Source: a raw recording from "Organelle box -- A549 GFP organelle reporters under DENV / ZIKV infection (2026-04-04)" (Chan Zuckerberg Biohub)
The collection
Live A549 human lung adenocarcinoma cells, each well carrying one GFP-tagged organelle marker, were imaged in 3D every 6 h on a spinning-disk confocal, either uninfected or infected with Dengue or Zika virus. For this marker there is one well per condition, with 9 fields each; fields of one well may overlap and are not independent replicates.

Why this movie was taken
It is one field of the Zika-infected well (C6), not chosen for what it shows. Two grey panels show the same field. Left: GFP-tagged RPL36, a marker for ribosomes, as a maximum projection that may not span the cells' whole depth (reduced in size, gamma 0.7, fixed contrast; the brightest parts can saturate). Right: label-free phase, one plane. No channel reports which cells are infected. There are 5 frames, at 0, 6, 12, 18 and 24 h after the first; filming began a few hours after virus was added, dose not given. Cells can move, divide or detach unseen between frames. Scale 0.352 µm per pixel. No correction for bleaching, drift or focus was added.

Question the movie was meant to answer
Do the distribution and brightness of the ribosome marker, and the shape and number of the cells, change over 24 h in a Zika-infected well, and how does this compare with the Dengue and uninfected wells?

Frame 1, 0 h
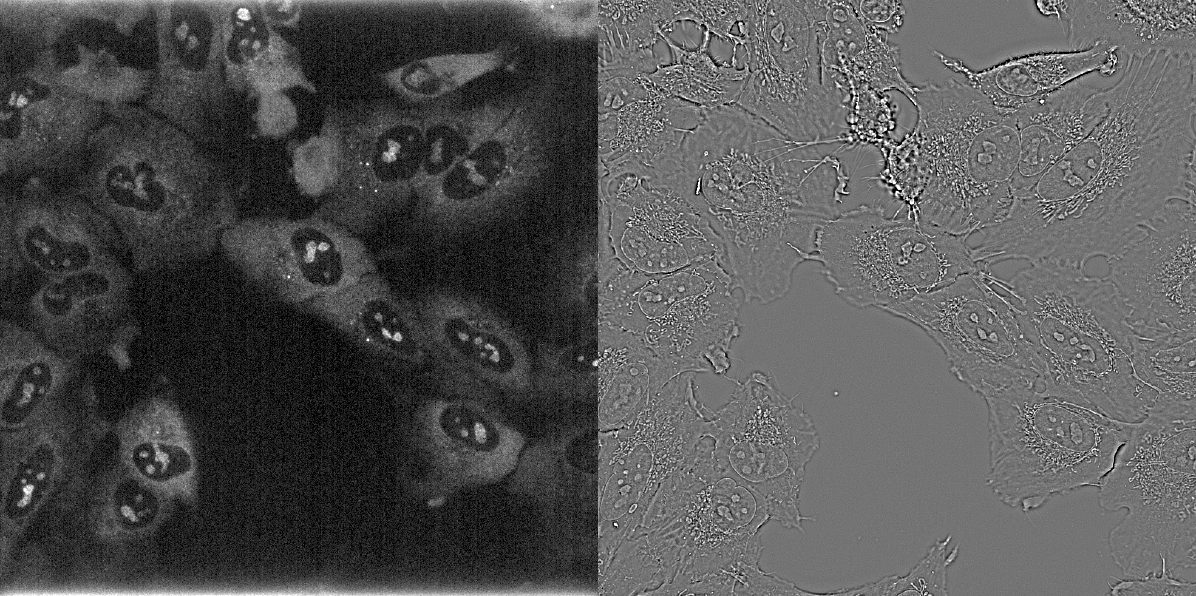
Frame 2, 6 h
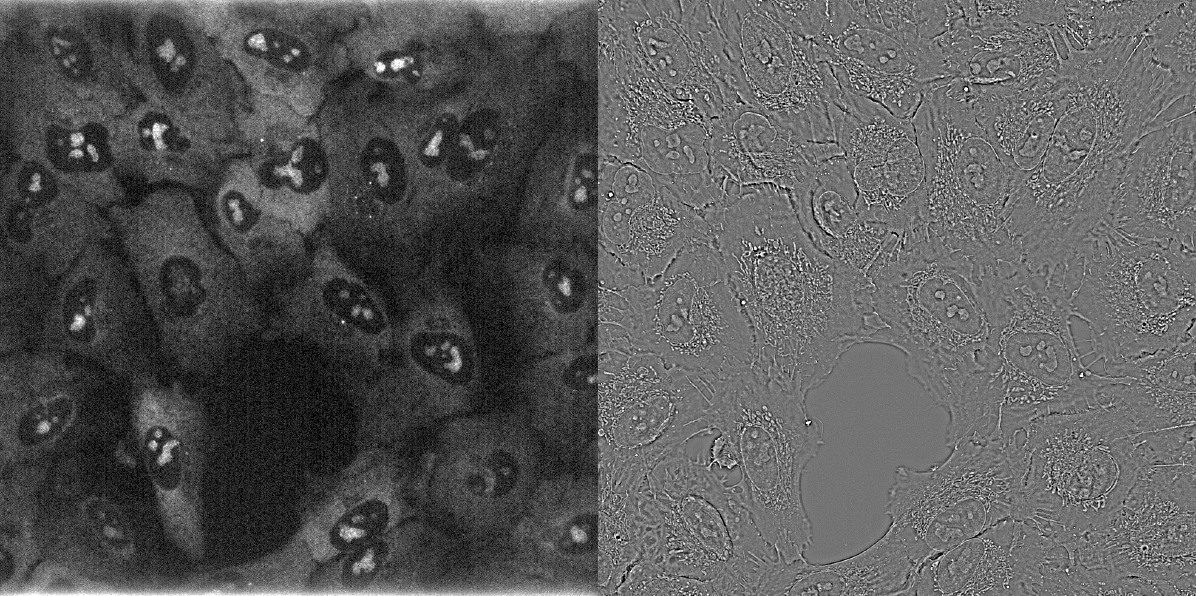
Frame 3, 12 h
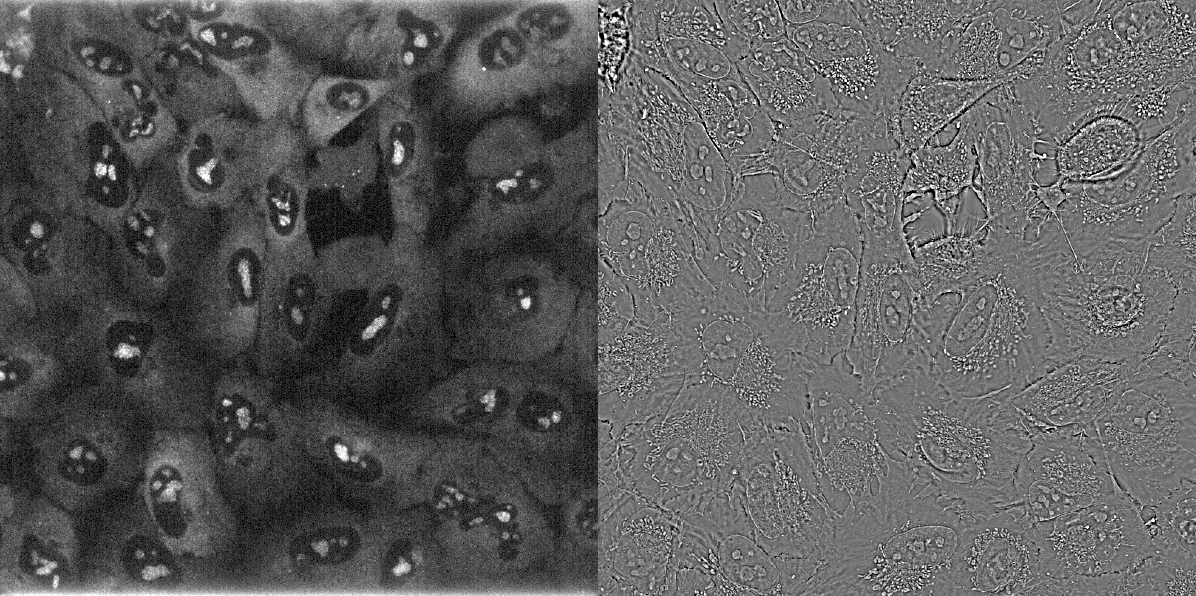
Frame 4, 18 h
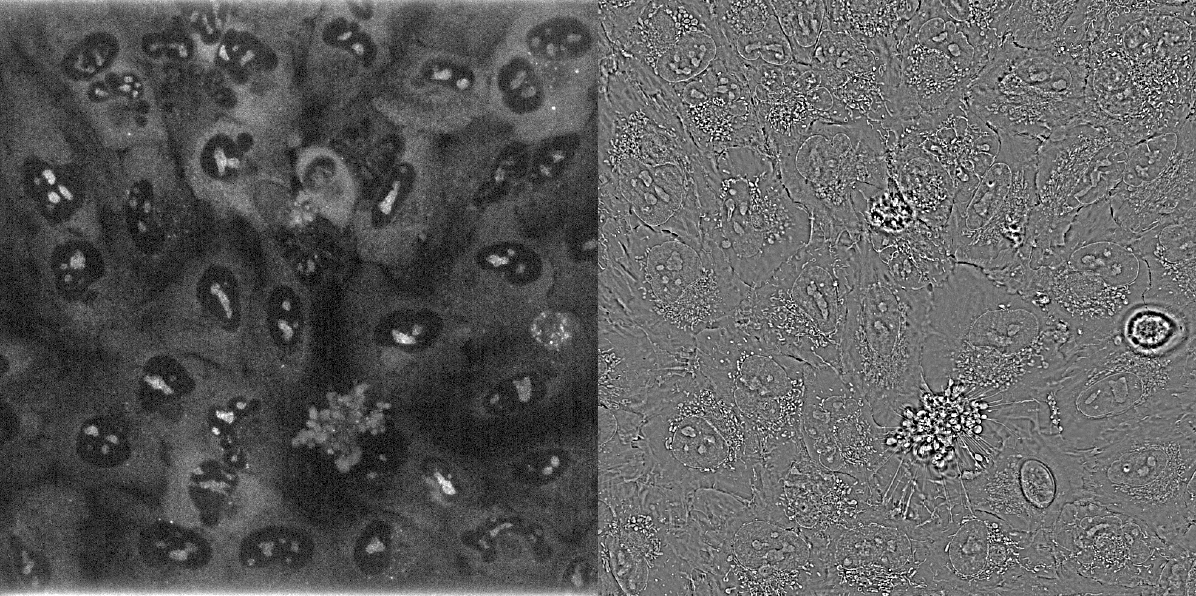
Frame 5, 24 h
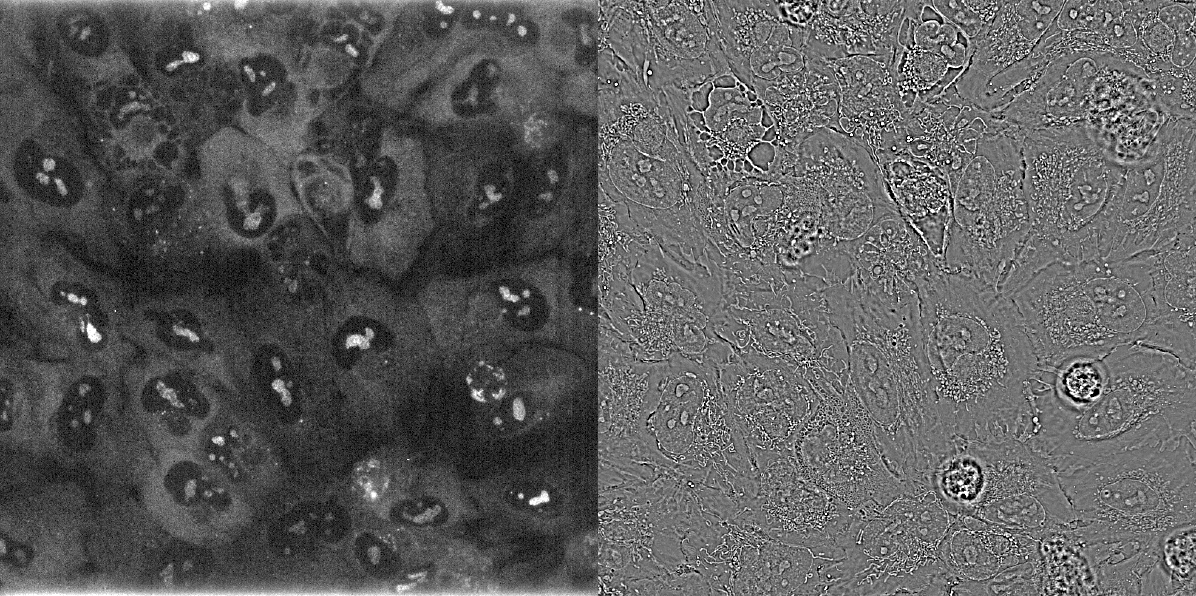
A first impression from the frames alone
One nucleus seems to go from lobed to beaded to bright nucleolar bodies without a dark nucleoplasm. In the close-ups, an attached cell has a lobed nucleus partly wrapped around a rounded mass at 12 h and a chain of small nuclear lobes holding separate bright bodies at 18 h. At 24 h the same place holds a cluster of bright, nucleolus-sized bodies in cytoplasm-like signal, with little dark nucleoplasm around them. RPL36 is normally kept low in the nucleoplasm, so the sequence could mean progressive nuclear fragmentation, failing nuclear exclusion, or an overlying cell filling in the dark zone of the projection. The cell has not rounded, so this is not ordinary apoptotic collapse. That it is the same cell is inferred from position. The notes mention beaded nuclei but not this sequence.

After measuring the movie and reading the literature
Broken-looking nucleus is probably one bent nucleus
In one cell of a Zika-infected well, a nucleus that seemed to break into beads and lose its dark interior is better read as a single bent nucleus curved around a granular mass, seen with poor contrast at the last time point.

What this rests on: 1 place in 1 field over 3 frames. The tests that would decide it, single z-slices, a DNA or lamin marker and an infection or ER label, cannot be run on these files. Same-cell identity was tested and is only partly supported.

The three GFP appearances are real: a two-armed nucleus at 12 h, a chain at 18 h, bright bodies with thin pale gaps at 24 h. Their reading as break-up or loss of nuclear exclusion is not supported. In phase, arcs at 18 h look like the ends of one nucleus, and at 24 h a convex edge still borders a granular mass; these outlines were read by eye and are incomplete.

The nucleoplasm does get paler. Against its field it moves from percentile 0.19-0.26 at 12 h to 0.81-0.91 at 24 h, and one clear nucleus nearby is darker, 0.075 against 0.118. That counts against a wholly ordinary nucleus. But the cell's own cytoplasm rises as well, and the difference between them is 0.057, 0.088 and 0.069 at 12, 18 and 24 h. A leak should shrink it; relative to 12 h it does not, though it falls from 18 to 24 h. Haze or an overlapping cell fits better. The images are maximum projections, which can fill a thin dark nucleus with light from above or below, and 6 h gaps can hide a swap of cells. So the projection alone could have made the 24 h appearance.

Nucleolar patterns at 18 and 24 h fit better than about 96 of 100 other groups one way, but about 24 of 137 did as well the other way; 12 to 18 h is no better than chance.

What bends the nucleus? Crescent nuclei capping a round body were found in a second cell here, in 1 of 2 other Zika fields and in the 1 Dengue field, picked by eye. Yet both uninfected fields contain lobed nuclei and one-sided granular patches, and one an arc-shaped nucleus. My automatic count failed. So a viral cause is a coin toss, and no well difference is claimed.

No source paper exists and the record reports no result. The nearest paper opened, PMC8699624, shows Zika viroplasms bending the nucleus into a bean shape by 24 h. PMC10754076 shows the compartment converging live, and PMC5915449 reports late nuclear fragmentation with cell death. All that is left as new is the beaded look with a ribosome marker, most likely a viewing effect.

Conclusion: an intact bent nucleus is the best reading (about 70%); viroplasm as the cause about 50%; fragmentation about 10%, leakage about 8%.

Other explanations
Causes can combine, so these overlap. 1) True fragmentation, about 10%. For: GFP chain at 18 h; vesicle-filled cytoplasm at 24 h. Against: apparent joined outline in phase, cell still spread, nucleoli persist. 2) Failing exclusion or envelope leak, about 8%. For: absolute nucleoplasm climbs to percentile 0.81-0.91, and 18 to 24 h contrast falls. Against: contrast at 24 h is no lower than at 12 h. 3) Overlying cytoplasm, including the bright left neighbour (0.285), as main cause of the pale look, about 30%; it fits an intact nucleus and needs slices. 4) Different cells: about 10% for 18 to 24 h, about 25% for 12 to 18 h. 5) Ordinary A549 lobed nucleus beside ordinary organelles, unrelated to virus, about 35%: for, 2 of 2 uninfected fields have lobed nuclei and one-sided granular patches; against, the clearest crescents on a round body that I picked are in infected wells, unblinded.

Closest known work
Nearest: PMC8699624 (opened, passages): Zika viroplasm becomes one large toroidal or spherical compartment beside the nucleus (23% of infected cells at 12 h, 79% at 24 h) and the nucleus is typically bent into a concave bean shape; DENV-2 similar. Same: side-on mass, concave nucleus, similar time scale. Differs: fixed stained SNB19 cells, no ribosome marker, no beaded chain in passages read. Left as new: only the bead-like look with RPL36, most likely a viewing effect. PMC10754076 (opened, passages): live ER clusters converge into perinuclear main replication compartments; beaded nuclei not found in passages read. PMC5915449 (opened, passages): perinuclear factories from 12 h in Vero cells; nuclear fragmentation with cytopathic effect by 72 h; differs in timing. PMC13288479 (opened; abstract): Zika replication vesicles cluster on one side of the nucleus in A549; nuclear shape not found in passages read. PMC5709411 (opened, passages): Zika disrupts nucleoli in neural cells; bright nucleoli persist here. PMC7354628 (abstract only): nucleoporin cleavage by the viral protease, relevant to a leak.

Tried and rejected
Nucleolar constellation matching: weakly specific for 18 to 24 h, no better than chance for 12 to 18 h; an earlier run returned nothing. Automatic solidity count of lobed nuclei: its outlines leaked into gaps and missed the target, median 0.74-0.82 in all wells, so it cannot say whether wells differ. Claim of no granular mass in uninfected cells: withdrawn after full-frame check. Frame-by-frame background subtraction: replaced by a range of fixed backgrounds. Bleaching: field mean is flat from 12 to 24 h (0.165-0.168) and saturation small.

